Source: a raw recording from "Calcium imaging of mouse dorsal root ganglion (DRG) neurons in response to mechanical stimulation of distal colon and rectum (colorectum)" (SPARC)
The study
The authors image dorsal root ganglia (DRG) from T12 to S1, still connected to the mouse colorectum ex vivo, to characterise how colorectal sensory neurons respond to mechanical and chemical stimuli and where they lie.

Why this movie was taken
It is one of many recordings made across ganglia, animals and stimuli, not chosen for what it shows. It films a T13 DRG of mouse 20200612 (female, 20.1 weeks, zymosan group). VGLUT2 sensory neurons express GCaMP6f (brighter when calcium rises); widefield. The stimulus, read from the file name, is probably graded colorectal distension (steps from 15 to 60 mmHg); onset times are not recorded. Top panel: fluorescence as deposited, reduced in size. Bottom panel: the same field, aligned, showing each spot's rise over baseline relative to its surroundings (black none, white 4%), lightly smoothed in space and time. It hides changes shared by the whole field; focus shifts, movement or debris can light it up, and rings or crescents are probably dust. 175 frames, 0 to 34.8 s, one kept in 12 of 2100, so brief events can be missed. Scale not recorded; the record's frame rate does not fit this file. Only a small share of a ganglion's neurons serve the colon.

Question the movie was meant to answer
Do any neurons in this ganglion change their calcium signal during the recording, and if so where and when?

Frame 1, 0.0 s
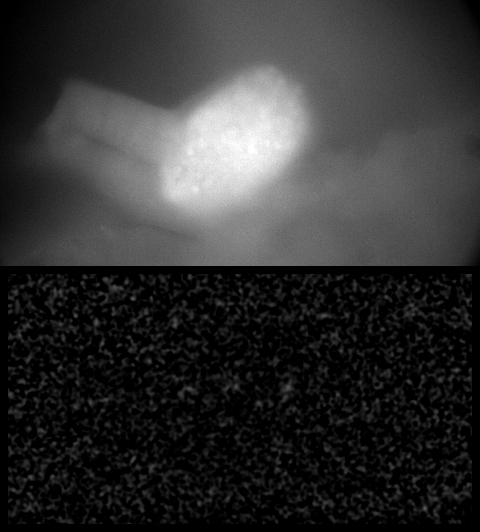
The T13 ganglion houses the cell bodies of sensory neurons whose axons split, one branch running to peripheral tissue and the other to the spinal cord. It stands out as a bright oval because VGLUT2 neurons packed with GCaMP6f fill it. The dimmer, cleft band leaving one side is probably nerve or root, where there are axons but no somata. A few cell bodies show as brighter spots mid-ganglion and toward the end nearest the band; their resting brightness could reflect more indicator, higher calcium or better focus, so it does not mark them as active.

From other work, thoracolumbar ganglia reach the colon through the splanchnic nerves. Stretching the wall opens mechanically gated channels in the endings, spikes travel to the ganglion, and when they invade the soma, voltage-gated calcium channels open and GCaMP6f brightens. Distension, if that is the stimulus, would ask which few cells respond and at what pressure. Zymosan can sensitise colonic afferents, but one recording cannot test that.

For now the ganglion appears quiet: the rise map carries similar weak speckle over neurons and surrounding tissue, and the slightly stronger patches over the ganglion are too faint to call calcium responses.

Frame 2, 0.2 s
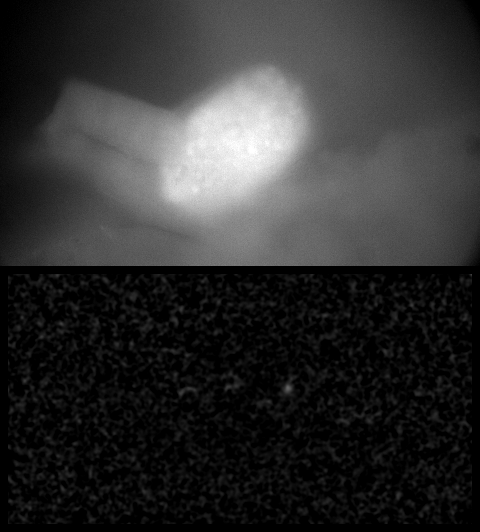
One neuron probably already has raised calcium as the recording opens. A compact, roughly soma-sized spot stands clear of the speckle inside the ganglion, near the margin away from the nerve-like band, in the same place as one of the faint patches at the start. That patch was nearly as strong, so the spot looks clearer mainly because the noisy first frame has given way to a quieter one. The rise is about 1%, well under the map's 4% ceiling, and no matching change is obvious by eye in the raw fluorescence.

If it is calcium, spikes have probably been reaching this soma and opening its voltage-gated channels, and the onset was missed. The ganglion holds still over this interval, which makes sideways movement a poor explanation, although drifting debris remains possible. The same site lights up in a shear recording of this ganglion, which favours a neuron that fires from time to time.

The faint arc near the band-side edge borders a round shadow that keeps its place between recordings, so it is dust rather than a cell. The other neurons show no clear rise.

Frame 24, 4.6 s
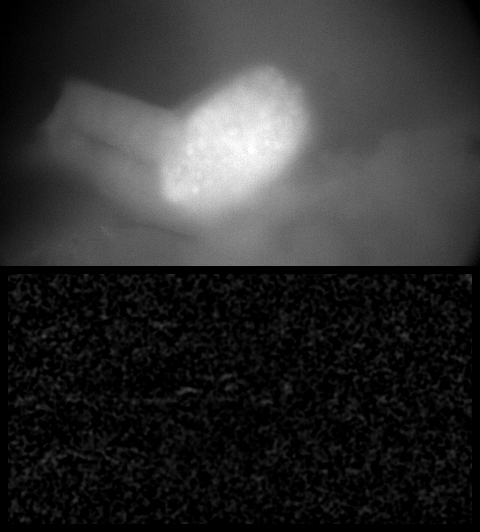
The far-margin neuron's calcium falls, partly rises again and starts to fall once more. Its spot holds to about 1.4 s, drops to under a third of its opening strength by 3.0 s, recovers to about three quarters at 4.0 to 4.2 s, and is near half by 4.6 s, always compact and in one place.

The recording has therefore probably caught the end of one calcium rise and a smaller second one. When spikes stop, pumps and exchangers clear calcium; in DRG somata GCaMP6f usually returns to baseline within 1 to 2 s of a spike [PMC6513768], so two humps over more than four seconds fit several irregular spikes. The ganglion keeps its position throughout, to within a few hundredths of a soma's width, so sliding tissue does not explain the fall and return.

The arc near the band-side edge persists as a thin curve without becoming soma-shaped, as dust would. No other neuron shows a convincing rise. Nothing yet suggests that the gut is being stretched, so this looks more like ongoing firing than a distension response.

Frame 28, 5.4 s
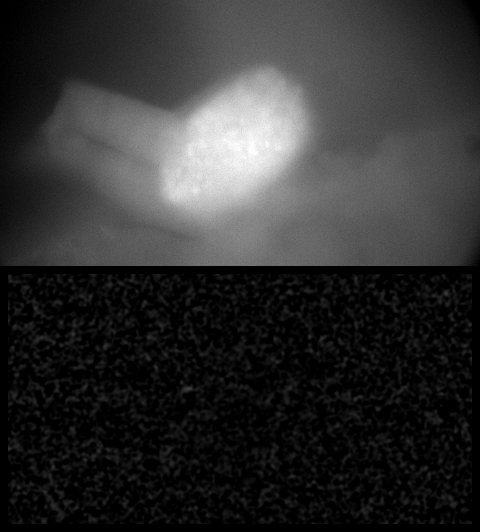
The far-margin neuron is probably still clearing its calcium, and no other neuron begins a rise. Its spot fades to about a third of its opening strength by 5.0 s, before the tissue moves, so this part of the decline is not a movement effect.

The ganglion then gives a small, sudden twitch. At 5.4 s it and the nerve-like band sit about a tenth of a soma's width to one side, after holding still since the start. The arc near the band-side edge and the fainter curved marks mid-ganglion weaken at the same moment, as expected when tissue slides beneath fixed dust; neurons firing independently would not fade together as crescents. The surrounding tissue moves less, so the pull acts mainly on the ganglion and its nerve, perhaps from the attached gut or its pressure line, though a knock to the bath could do the same. Weak firing that adds too little calcium to show above this noise remains possible.

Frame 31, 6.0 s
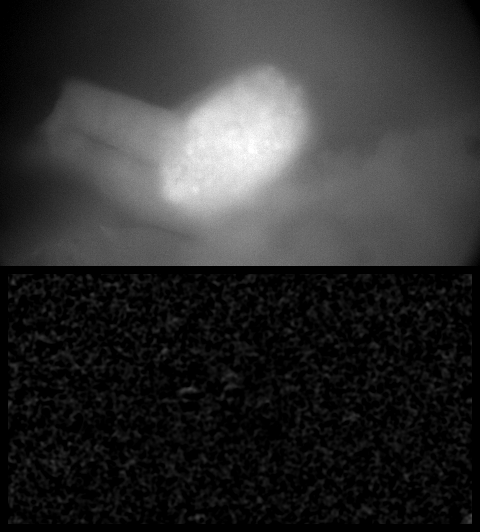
The ganglion springs back, and no neuron begins a calcium rise. By 5.6 s it has returned to about where it had been since the start, so the twitch lasted no more than a few tenths of a second. The arc at the band-side edge strengthens from its remnant into a flattened crescent and weak curved patches reappear mid-ganglion. All of them lie along the edges of round, fixed shadows, and they come back because the tissue is again offset from its reference position, not because somata are filling with calcium. The cell bodies keep the same sharpness, so this is a sideways slide rather than a change of focus.

So brief a jerk followed by full recoil suggests elastic tissue tugged and released, possibly through its nerve by the gut or the pressure line; a bath disturbance cannot be ruled out.

The far-margin candidate lingers only as a weak trace, at about a quarter to a third of its opening strength, as expected late in calcium clearance.

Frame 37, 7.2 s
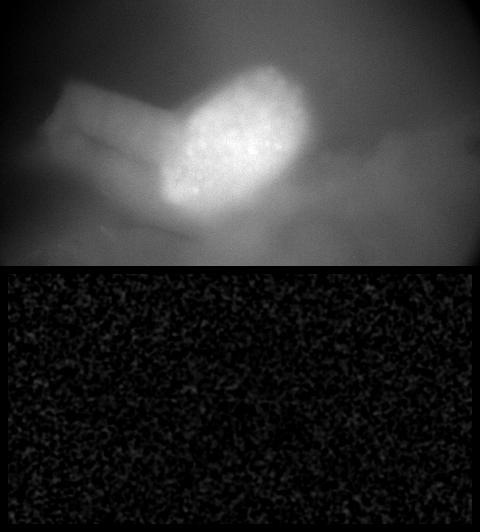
The far-margin neuron finishes clearing its calcium, and the ganglion shifts to a new position. The neuron's spot is a trace until about 6.4 s and is lost in the speckle by 6.8 s, so its activity ended before the shift; no other soma rises.

At 6.8 to 7.0 s the ganglion and the nerve-like band slide sideways together by about a tenth of a soma's width, in the same direction as the earlier twitch. This time they stay displaced to 7.2 s. The crescent at the band-side edge shrinks to a small arch and the mid-ganglion patches vanish, as edges of fixed dust would when the tissue moves nearer its reference position.

With no heartbeat or breathing in this preparation, something attached to the ganglion is probably pulling on it. Gut distension transmitted through the nerve would do that, and a second distension recording of this ganglion also shifts at about this time. If this is the first, mildest stretch, it has not yet produced a detectable soma response.

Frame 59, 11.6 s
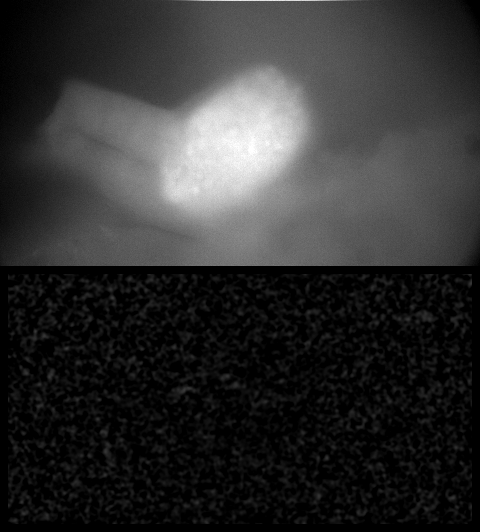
The ganglion is held slightly displaced for about four seconds and then let go, with no neuron raising its calcium. It keeps its new position from 7.0 to 11.2 s, then slides back by 11.6 s to about where it began. Through the hold no soma-sized spot rises and persists; the arch at the band-side edge stays near the noise, and it and a mid-ganglion streak strengthen on release because fixed dust is again offset from the tissue.

A quick shift, steady hold and quick release is what a step of gut pressure might do by tensioning the nerve. The same kind of ex vivo preparation has been distended in 5 s steps of 15, 30, 45 and 60 mmHg [PMC6513768], and another distension recording of this ganglion moves at the same times. This is therefore probably the first and weakest step, although pressure itself is not recorded. If so, any colonic neurons seen here were below threshold, or fired too little to detect.

The bright strip that appears at the field edge also turns up at the same time in other recordings, whatever the stimulus, so it belongs to the recording rather than the tissue.

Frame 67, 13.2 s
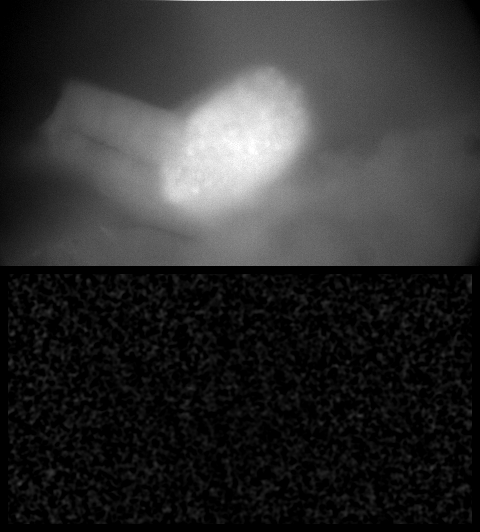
The ganglion rests for about one and a half seconds and then begins to shift again, with no neuron raising its calcium. It holds its released position from 11.6 to 12.8 s, close to where it sat at the start. The arch at the band-side edge stays weakly visible until about 12.6 s, then goes as the tissue starts to slide at 13.2 s in the same direction as before. The mid-ganglion streak and the patches outside the ganglion also disappear, none having become a lasting, soma-sized spot. The somata are no sharper or softer than before, so this is sideways movement, not a focus change.

The new shift begins about 6.4 s after the first, following a hold and a short rest, which suits a programmed series of gut distensions better than irregular tugging or bath drift. If a second pressure step is starting, no soma has answered it so far; the silence cannot separate colonic neurons below threshold from ones firing too weakly, or lying too deep, to detect.

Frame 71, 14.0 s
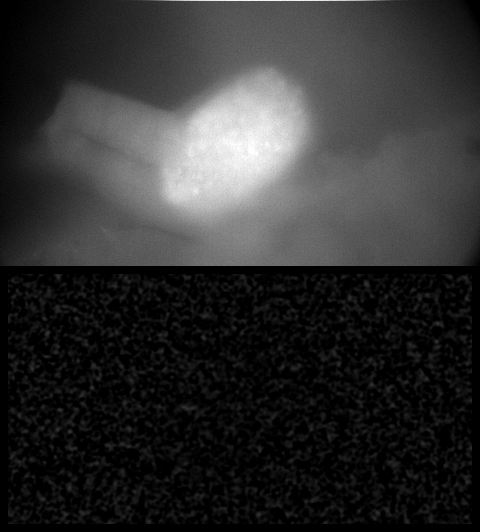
The ganglion completes a second, larger shift by 13.6 s and stays there, while its neurons remain quiet. It now sits about a sixth of a soma's width from its rest position, nearly twice the first displacement and in the same direction. If the movement comes from the distended gut pulling on the nerve, a bigger shift fits a higher pressure step.

The faint, flattened streak just inside the band-side margin appears with this move. It lies along the opposite edge of the same round shadow that produced the arch: the tissue has passed its reference position, so the other rim of the fixed dust lights up. It is therefore not a soma filling with calcium, and it needs no change in focus; the cell bodies keep the same sharpness.

No soma-sized spot rises elsewhere, and the far-margin candidate remains silent. Any neuron recruited by this stretch has not yet added enough calcium to show.

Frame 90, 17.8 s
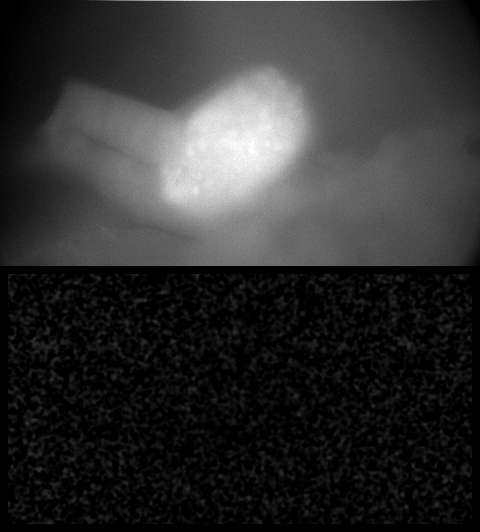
The ganglion is held in its second displaced position until about 17.6 s and is then released, and no neuron raises its calcium at any time during the hold. The flattened streak inside the band-side margin lasts as long as the displacement and fades as the tissue starts back at 17.8 s. It never becomes compact or grows, as expected for the rim of fixed dust and unlike a soma, which would brighten across its whole body.

The hold lasts a little over four seconds, much like the first, and the release is again abrupt. Repetition with a larger displacement strengthens the view that the gut is being stretched in steps, each pulling on the ganglion through its nerve.

About halfway through, then, two probable distension steps have passed without a detectable soma response. That is plausible: few T13 neurons are expected to serve the colon, and those that do may respond only to stronger stretch. The far-margin neuron was active before the first of these steps and has not answered either of them.

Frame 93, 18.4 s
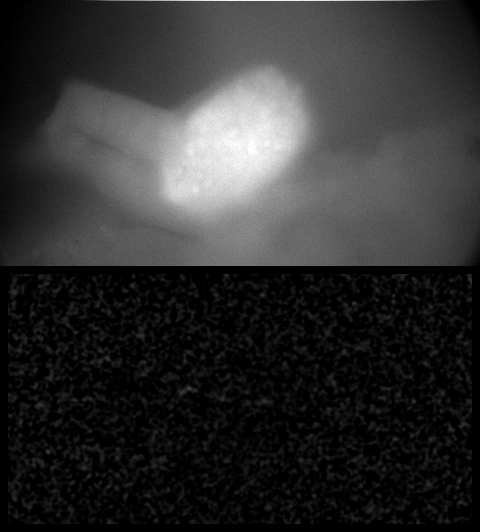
The ganglion finishes sliding back to rest by 18.2 s, and no neuron shows a convincing calcium rise. It lies close to the position it took between the first two holds. The small arch at the margin where the nerve-like band joins returns as a trace at 18.2 s and is slightly clearer at 18.4 s, because the fixed dust there is offset from the tissue on the resting side again. It stays thin and bent rather than filling out into a soma, and the cell bodies keep the same sharpness, so no change in depth is needed.

That the tissue recoils to nearly the same place after each hold points to an elastic pull that is applied and removed, as a distended gut tensioning the nerve would do, rather than drift of the bath or dish. With the pull off, colonic afferents that fire only while the wall is stretched should be quiet, and no calcium rise that would mark sustained after-discharge appears.

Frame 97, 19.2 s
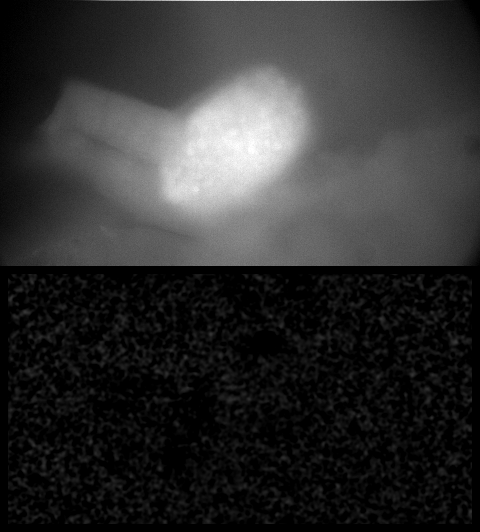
The ganglion is at rest between holds, with no neuron raising its calcium. The arch at the band-side margin flattens into a short bar by 18.8 s and is nearly gone at 19.2 s; it never fills out into a soma.

The loss of signal that appears by 19.2 s is not a neuronal change. In the raw fluorescence a broad dark blur, about 4% dimmer than its surroundings at its centre, lies mainly over the bath and tissue beyond the end of the ganglion away from the band. The ganglion itself has not moved or blurred. A shadow that wide, much of it where there are no sensory somata, fits out-of-focus debris or a bubble drifting through the bath; neurons falling silent would dim as single somata. The rise map's smoothing in time lets a dark patch show slightly before the object arrives, and its smaller dark areas near the band-side end belong to the same disturbance.

No distension response is detectable here, which is expected if the pressure is off.

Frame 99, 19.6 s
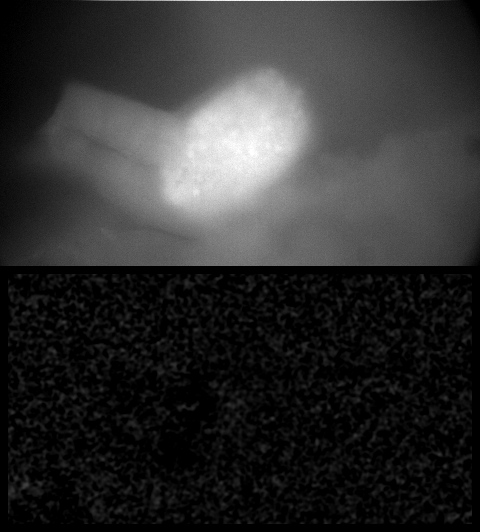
Two separate things happen to the ganglion within half a second, and neither is a calcium change. At 19.4 s a broad shadow lies over the band-side end of the ganglion and into the nerve-like band, dimming it by up to about 6%; by 19.6 s it has moved on beyond them. It crosses axons, somata and bath alike, so it is probably a bubble or out-of-focus debris drifting past. The map spreads it over neighbouring moments and adds a faint rim outside it.

Between 19.4 and 19.6 s the ganglion and the band also jump sideways by about a quarter of a soma's width, in the same direction as the two earlier shifts and further. This is probably the start of a third, stronger pull from the gut, arriving about 6.3 s after the second began. The thin mark that returns at the band-side margin is dust now offset on the other side.

No neuron shows a convincing rise, though a weak one under the passing shadow could have been masked.

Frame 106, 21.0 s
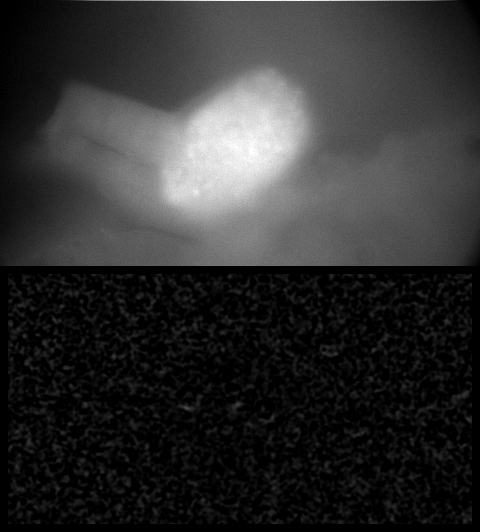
The ganglion is held in its third displaced position, further out than the first two, and no neuron shows a convincing calcium rise. The losses clear by 19.8 s because the shadow has left the field, too quickly for neurons falling silent and recovering. From 19.8 to 21.0 s the displacement is steady, and the crescent at the band-side margin, a short mid-ganglion streak and a third mark farther across stay visible with it. Each follows the rim of a round shadow that keeps its place in other recordings, as does the tiny ring just outside the far margin, where no sensory somata are expected. They are dust, and they will stay lit for as long as the tissue is pulled aside.

If each hold is a step of gut pressure, stretch has now been applied for more than a second at the third level. Afferents with a low threshold should already be firing, so the quiet suggests that this view of T13 contains few of them, or that their spikes add too little calcium to detect.

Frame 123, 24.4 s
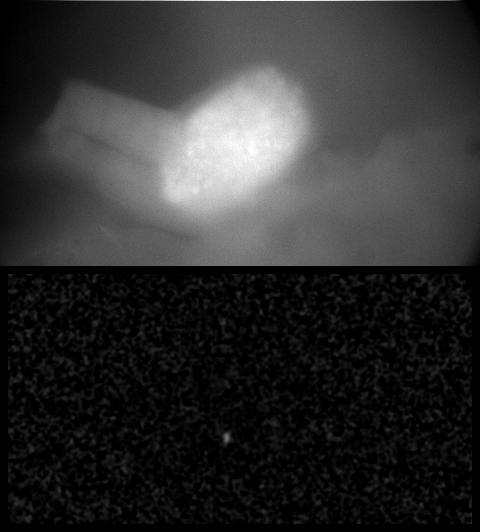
One neuron raises its calcium, the first clear response in this ganglion. Well inside the soma-filled region, in the half toward the band, its spot is absent at 22.2 s, visible at 22.8 s, brightest at 23.2 to 23.4 s, and still about two thirds as strong at 24.4 s. In the raw fluorescence this soma brightens by about 3% relative to its surroundings, similar to what single spikes give in such preparations [PMC6513768], though blur from other depths dilutes it. A rise within about a second, then slower fading, fits a short burst of spikes admitting calcium through voltage-gated channels.

Movement does not explain it. The ganglion holds its third displaced position while the spot grows, then slides back at 24.4 s, and the spot keeps its place on the tissue.

If the hold is a pressure step, this cell fires nearly three seconds into it, having ignored two weaker ones, as a high-threshold colonic afferent might. In another distension recording of this ganglion, a spot within a soma's width rises at the same time. Yet the same site also lights up in a shear recording, so it does not fire only to distension.

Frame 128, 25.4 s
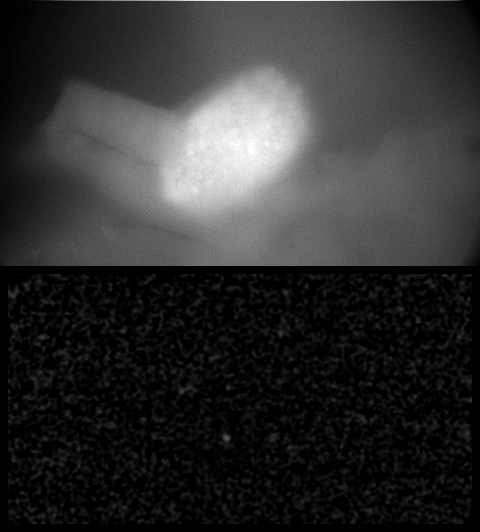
The responding neuron is probably clearing its calcium. Its spot stays compact and in one place within the soma-filled region, holds fairly steady to about 25.0 s, and falls to about half its peak by 25.4 s, still well above the speckle. In DRG somata, GCaMP6f usually returns to baseline within 1 to 2 s of a spike [PMC6513768], so a plateau to 25.0 s, more than a second and a half after the peak, suggests that some spikes continued; slow calcium clearance in this cell could contribute, and the map's time smoothing adds a little.

The ganglion is back near its rest position, so the arch at the band-side margin returns as a trace. If the third pressure step ended with that release, this neuron kept firing for a short while afterward, or was not driven by stretch alone. That its signal ignored the release favours calcium over movement.

A fainter patch nearer the ganglion's margin at 25.4 s is too close to noise to count as a second responder. The other neurons remain quiet.

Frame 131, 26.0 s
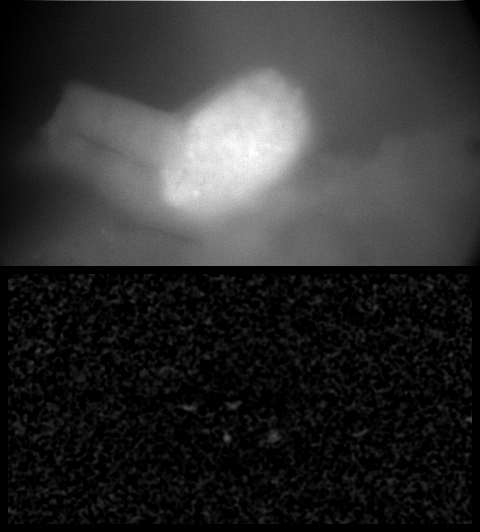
A second neuron is probably raising its calcium near the ganglion's margin, while the first one's clearance stalls. The faint patch that I dismissed as noise at 25.4 s is clearer at 25.6 and 25.8 s and broader by 26.0 s. It strengthens while the ganglion is still at rest, before the streaks return, so calcium entering one soma is the better explanation. The rise is small, under 1%, and its blurred outline could mean a cell below the focal plane.

The first spot stays compact and in place with no further dimming from 25.4 s, so that neuron may still be firing or clearing calcium slowly.

At 26.0 s the ganglion jumps sideways again, by about a third of a soma's width within one sampling interval, and the streaks near the band-side margin and mid-ganglion return as dust edges. This is probably the start of a fourth, stronger pull. Movement may add to the patch's last broadening beside the ganglion's steep edge, but it did not start the rise. As both cells were active with the tissue released, neither signal is simply locked to stretch.

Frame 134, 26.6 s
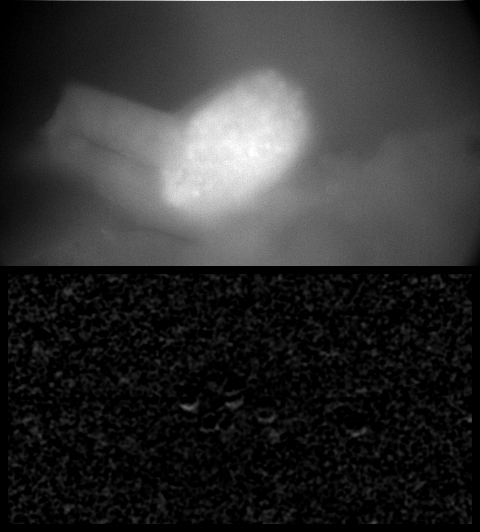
The ganglion completes its largest displacement, and both neurons lose most of their signal just afterward. By 26.4 s the tissue has moved by about two fifths of a soma's width since rest, nearly twice the third shift, as expected if gut pressure has been stepped up again. The first cell's spot is still compact at 26.2 s, weaker at 26.4 s and a faint trace by 26.6 s; the patch nearer the margin peaks around 26.2 s and is only a trace by 26.6 s.

Clearance by pumps and exchangers could produce such a fall once firing stops, but two unrelated cells need not fade together. The somata soften very slightly with this shift, so a small tilt or focus change may have removed part of both signals. The first spot, however, came through the previous release unchanged, so movement alone is not a full explanation.

The crescents strengthen together, including one outside the ganglion where no sensory somata are expected, because fixed dust is now further from its reference place on the tissue. So far, stronger stretch has not produced a fresh rise in either cell.

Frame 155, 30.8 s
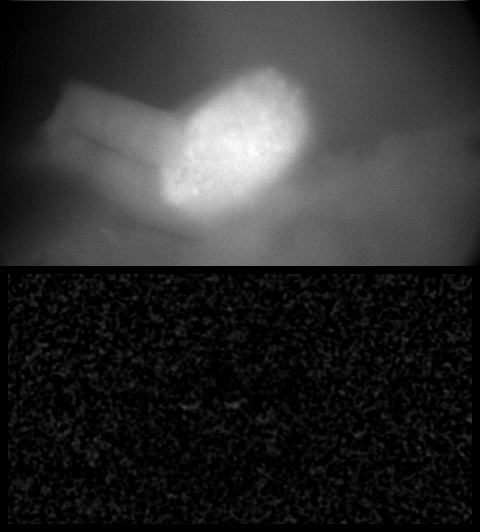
Both candidate neurons probably fire again, weakly, while the ganglion is held in its largest displacement. The patch in the lower mid-ganglion lies exactly where the first neuron responded: it builds from 27.0 s, reaches about two fifths of that earlier peak at 27.6 to 28.2 s, and fades by 29.0 s. The marginal neuron's patch returns on its own earlier site from about 29.6 s, peaks at 30.0 to 30.2 s and has dropped by 30.6 s. The tissue stays still throughout both rises, and the marginal fall comes before the release, so movement does not account for them. Separate small rises in the same somata fit a few spikes each.

The ganglion keeps its position from 26.4 to 30.6 s and lets go at 30.8 s. The crescents, fixed dust against displaced tissue, hold and weaken with it. This fourth hold is the largest of a graded series of four, each lasting between four and five seconds, which closely matches four distension steps. Neither neuron rises at its onset; both fire later in it, so a link to strong stretch is possible but loose.

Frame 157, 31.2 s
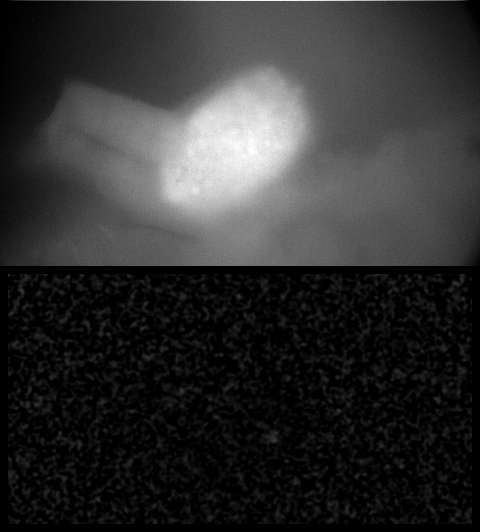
The marginal neuron probably raises its calcium a third time, weakly. A faint, roughly soma-sized patch is barely visible at 31.0 s and a little clearer at 31.2 s, on the same spot of tissue where patches appeared around 26 and 30 s. It stays far below the map's ceiling, with no counterpart obvious by eye in the raw fluorescence. A few spikes reaching one soma could add this little calcium.

The ganglion has just slid back to rest, finishing by about 31.2 s, and the dust crescents near the band-side margin and mid-ganglion have gone. This site has now brightened with the tissue at rest, fully displaced and just released. An edge effect would depend on tissue position, so recurrence in one place at different positions favours a single, intermittently active cell. The somata are no softer than before the release, though the patch remains weak enough for noise to shape it.

If the fourth hold was a distension step, this activity outlasts it. The first mid-ganglion neuron is near baseline.

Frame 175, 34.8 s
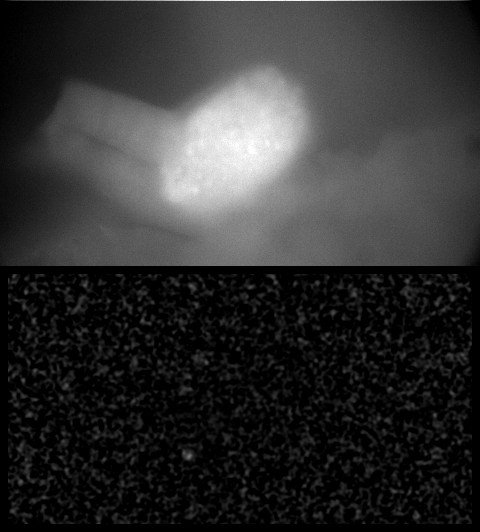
A neuron at the ganglion's band-side end raises its calcium as the recording stops. Its spot is faint from about 32.4 s, clearer by 34.0 s, and climbs steeply to its brightest and most compact at 34.8 s, in one place. Growth over a second or more fits repeated spikes adding calcium faster than pumps remove it. The spot lies on or beside a soma already bright at rest, but the ganglion stays nearly still and the cells keep the same sharpness, so refocusing explains it poorly. The map is noisier in this last frame, which may exaggerate the final step, and no recovery is recorded. A spot within a soma's width of this one also lights up in a shear recording.

The first mid-ganglion neuron shows two small rises, near 32.0 and 32.8 s, at about a third of its main peak, as if still firing now and then. The marginal patch has faded by 31.8 s.

The band-side neuron fires seconds after the last probable distension step ended. Overall, four neurons probably changed their calcium, but none did so in step with stretch.

